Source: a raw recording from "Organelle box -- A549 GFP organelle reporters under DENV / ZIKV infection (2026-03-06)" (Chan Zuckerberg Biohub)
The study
Live human A549 lung adenocarcinoma cells, each well carrying one GFP-tagged organelle marker, were imaged every 6 h on a spinning-disk confocal in two uninfected wells, a Dengue-virus well and a Zika-virus well. The PEX3 set has 17 uninfected, 9 Dengue and 8 Zika fields.

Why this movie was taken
It is one uninfected control field (well B6), collected for comparison with infected fields filmed with the same marker, layout, scale and fixed contrast. It was not chosen for what it shows and may be uneventful. Left: GFP-tagged PEX3, a peroxisome marker, as a maximum projection that may not span the cells' whole depth, shown at reduced size with gamma 0.7; the brightest parts can saturate. Right: the same field in label-free phase, reconstructed from brightfield, one plane. 0.353 µm per pixel. Only 4 frames, at 0, 6, 12 and 18 h after the first frame, so cells can move, divide or detach unseen between frames. No virus was added to this well. No correction for bleaching, drift or focus was added.

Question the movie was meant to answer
In uninfected cells, do the amount, brightness and distribution of the PEX3 signal, and the number, shape and position of the cells, change over 18 h, and if so how?

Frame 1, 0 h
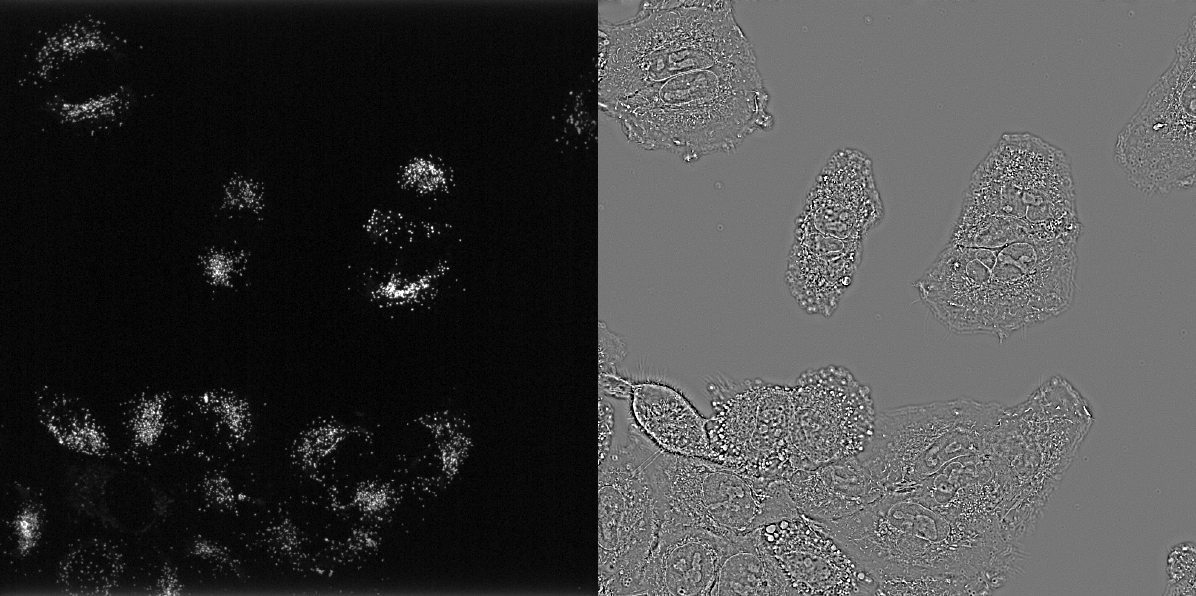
These A549 cells are lung epithelial cancer cells that attach, crawl and divide as small islands. Their peroxisomes break down very-long-chain fatty acids, help make ether lipids and clear hydrogen peroxide. PEX3 sits in the peroxisomal membrane and docks PEX19, which delivers new membrane proteins, so GFP-PEX3 reports where peroxisomes are and roughly how much marker they carry. In other work, peroxisomes carry antiviral MAVS, and Dengue and Zika infection reduce peroxisome number [PMC8874546]. This uninfected well shows how much they vary without virus.

At the start the population is well attached and subconfluent, covering just under half of the substrate as isolated groups of two to four nuclei and a larger colony below. Most cells hold many separate PEX3 puncta, clustered beside the nucleus or curved around it and sparser toward the margin, probably reflecting microtubule-based positioning. In the right island, two nuclei pressed together share one PEX3 crescent, as close neighbours or one binucleate cell might. Marker level varies: one flat colony cell has only a faint, diffuse haze around a dark nucleus, perhaps from low expression, mistargeted PEX3 or autofluorescence.

Cell state also varies. Some cells are thin and spread, others are packed with refractile granules or vesicles, possibly lipid droplets or lamellar bodies. A thick, spindle-shaped cell at the colony edge, fringed with fine fibres and with no resolved nucleus, may be retracting, spreading or starting to round up. No cell is clearly in mitosis.

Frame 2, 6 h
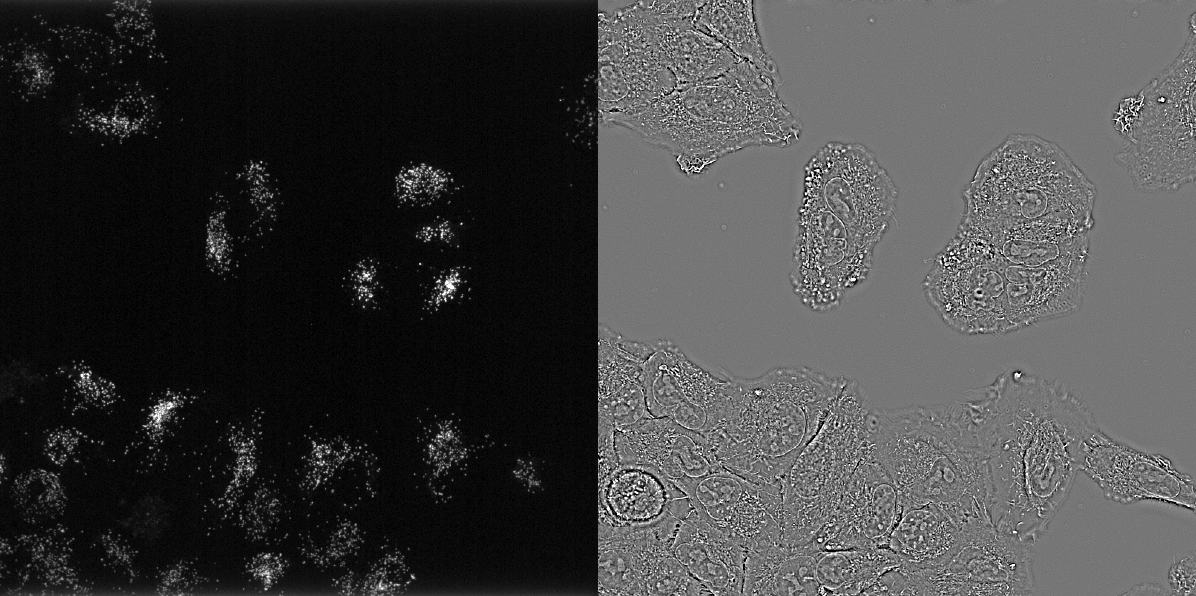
The uninfected cells keep spreading, and their peroxisomes reposition without loss. PEX3 still forms discrete puncta, about six per 100 µm² of cell area as at the start, clustered beside nuclei and regrouped as cells change shape. The lower colony is flatter and more continuous, with far fewer refractile granules along its upper edge, perhaps through vesicle turnover, thinning or cell exchange. Where the thick spindle-shaped cell lay there are now two spread cells, each with its own PEX3 cluster and together carrying about as much signal as it did. It may have divided, or simply re-spread beside a neighbour.

The colony is also proliferating, probably: one cell has rounded up to about 20 µm across with a sharp refractile border and no visible nucleus, most likely for mitosis. Its puncta form a shell around a PEX3-poor centre, rather than the clusters at the spindle poles reported in HeLa cells [PMC2633614].

In the right island, the shared lower crescent has split into two pools on the outer sides of the paired nuclei, with little change in summed signal. Since both nuclei were already present, the peroxisomes moved apart without needing a new division. The upper left island shows more cells than before, by division or by movement into the field.

An elongated cell with few puncta now extends beyond the colony's right edge, probably migrating. Two colony cells show weak, diffuse signal; whether either is the dim cell seen earlier cannot be told.

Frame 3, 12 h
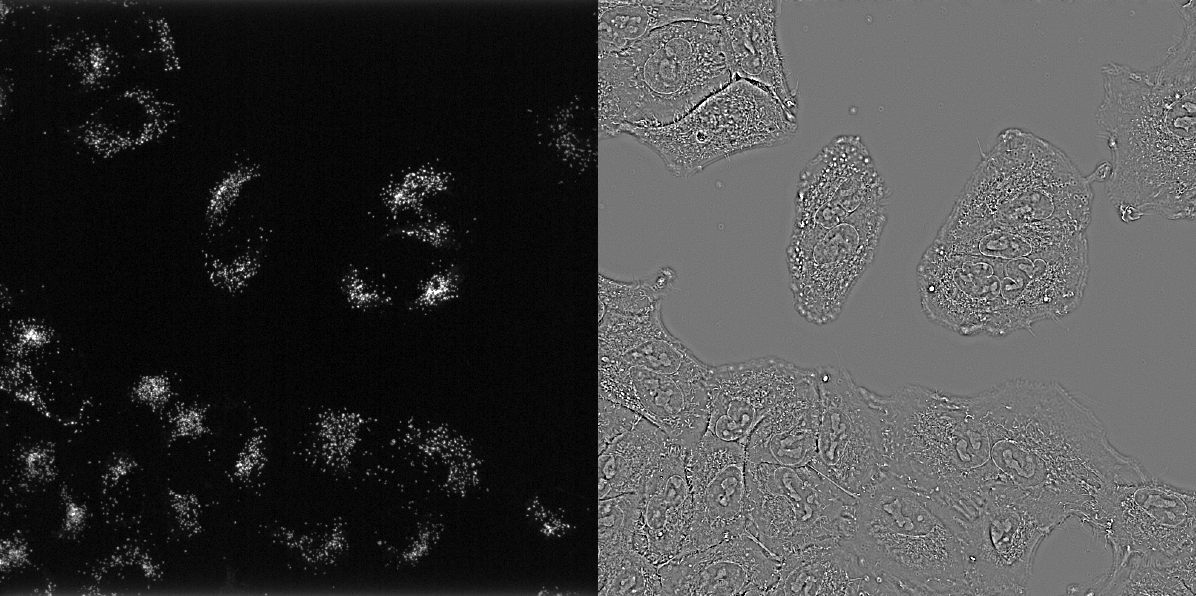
The uninfected colony is filling its substrate by spreading and probably by division, while its peroxisomes persist. The left margin has advanced by roughly 18 µm, and the elongated cell beyond the right edge is now broader and joined to the colony around a cell-free gap.

The rounded cell is gone and flat cells occupy its place, as expected if it finished mitosis, though daughters cannot be identified. Higher in the colony, one cell with a large nucleus, about 18 by 22 µm, and one PEX3 cluster has given way to two adjacent cells with smaller nuclei and compact clusters of similar strength on either side of a new border. Division with a near-equal share of peroxisomes fits best, though cell rearrangement is not excluded.

In the upper left island, the lowest cell has thickened: its borders with neighbours are strongly refractile, its nuclear outline can no longer be resolved, and its peroxisomes curve around a wide empty centre. It may be contracting or beginning to round up for mitosis, although it is still angular.

In the two-cell island, the PEX3 pools again lie toward opposite ends, probably as nuclei and microtubule arrays reoriented. The neighbouring island keeps four clusters beside its nuclei. Just behind the advancing left margin, puncta line up along one cell's rear border with an inner neighbour and curl under its nucleus, perhaps following microtubules or confined cytoplasm.

The weak, diffuse cells are no longer obvious: they may have moved or changed expression.

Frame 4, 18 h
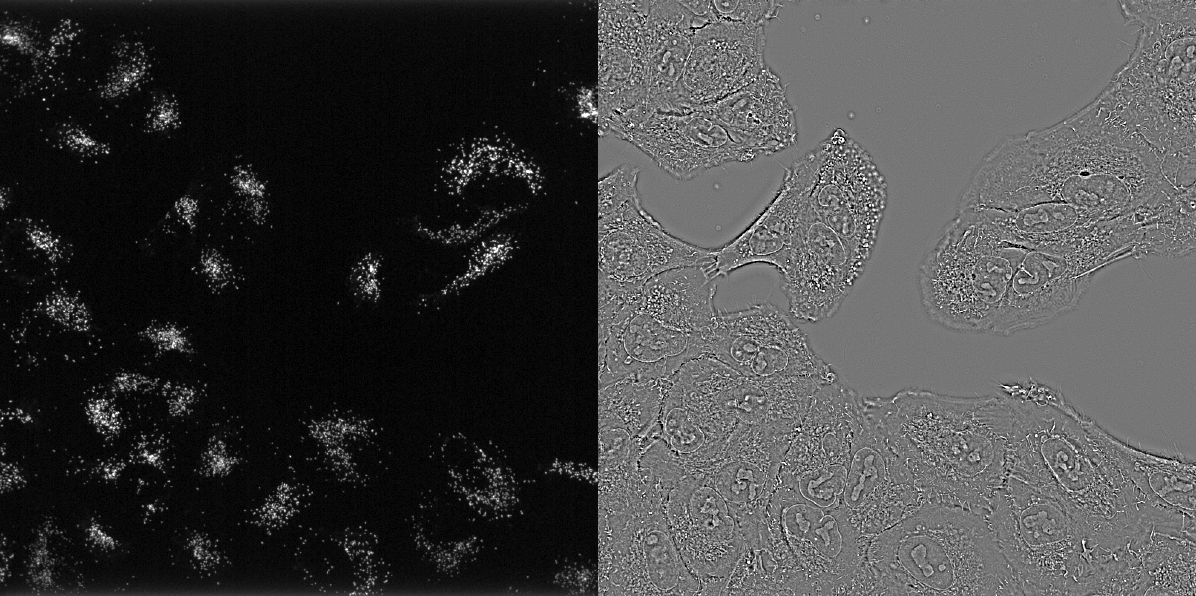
The uninfected islands are joining into a more continuous sheet, now covering about 70% of the field, and their peroxisomes rearrange with the cells. The left two-cell island connects to the lower colony through a third cell with its own PEX3 cluster. This cell could be a migrant or a daughter from an unseen division. Its concave, refractile borders suggest actomyosin tension between adhesions.

In the upper left island, the thickened cell has been replaced by two flatter cells, each with a small nucleus and a compact PEX3 cluster. The clusters carry nearly equal signal, and at 6 h the cell here had one much larger nucleus, about 24 by 15 µm against roughly 13 by 9 µm now. Mitosis with an even share of peroxisomes is the likeliest reading, though the division itself fell between frames.

The right island has merged with its neighbour. Two PEX3 pools are drawn out along the newly elongated cells, while another arches around a nucleus. Peroxisomes probably follow the microtubules and cytoplasmic space as cells stretch. A seam now passes between the island's paired nuclei, favouring two cells over one binucleate cell. The arc of puncta behind the left margin is gone, so it was transient.

Cells have closed the gap in the lower colony, although a short stretch of its upper right margin has pulled back by several micrometres, leaving a refractile, ruffled patch, while the margin beyond it advanced. PEX3 stays punctate, with signal per cell area unchanged. This control shows crowding and repositioning without peroxisome loss; more clusters need not mean more peroxisomes per cell.

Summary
These uninfected A549 cells form islands that spread, meet and close gaps, while their peroxisomes move with each cell's nucleus and shape. GFP-PEX3 marks the peroxisomal membrane. At 0 h it forms discrete puncta, mostly clustered beside nuclei, in separate islands and a lower colony. By 6 h the colony is flatter and less granular, a rounded cell suggests mitosis, though no condensed chromosomes are resolved, and one PEX3 crescent in the right island has split between two nuclei already present at 0 h. By 12 h flat cells occupy the rounded cell's place, a likely sister pair has appeared in the colony, the left margin has advanced, and a cell in the upper left island has thickened. By 18 h two smaller cells with matching PEX3 clusters lie in its place, probably its daughters. The left island is bridged to the colony, the right island has joined its neighbour, and the lower gap has closed, though one short margin has pulled back. Peroxisome pools stretch in elongated cells and arch around some nuclei, probably guided by microtubules.

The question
Largely yes for the field, only partly per cell. Cell cover rises from about 47% to 70%, and cell-associated clusters from about twenty to over thirty by rough count. Division and migration into the field probably both contribute, but 6 h gaps prevent tracking. Total PEX3 signal rises by about half, in step with cell cover: signal per cell area and puncta density, about six resolved puncta per 100 µm², stay flat within about 10%, with no sign of loss or bleaching. Two other uninfected fields from this set behave similarly. Distribution clearly changes between perinuclear clusters, arcs and elongated pools. Peroxisome number and PEX3 amount per cell remain unresolved, because cell borders are not labelled, crowded puncta merge, a few of the brightest saturate and the projection may miss depth.

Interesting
1. Two probable divisions, in the colony by 12 h and the upper left island by 18 h, leave neighbouring cells with smaller nuclei and nearly equal PEX3 pools. An even share would agree with the ordered, spindle-pole inheritance reported in other mammalian cells [PMC2633614], yet the rounded cell at 6 h shows a shell of puncta rather than two polar clusters. Confidence is moderate for division, low for mechanism. DNA and tubulin labels filmed every 5 min would show how A549 cells share peroxisomes.

2. Refractile granules decline along the colony's upper edge between 0 and 6 h, but persist in the small left island to 18 h. Contact or spreading may alter lipid or vesicle storage, although cell exchange could explain the colony change. Confidence is low. Lipid-droplet and lamellar-body markers could be followed in cells plated at controlled densities.

3. A process about 10 µm long, with a ruffled tip, spans the gap between the right island and its neighbour at 12 h, before they are joined at 18 h. It may be an exploratory contact that guides merging. Confidence is moderate for the sequence, low for guidance. Faster imaging with actin and E-cadherin markers, plus laser cutting of such processes, would test it.

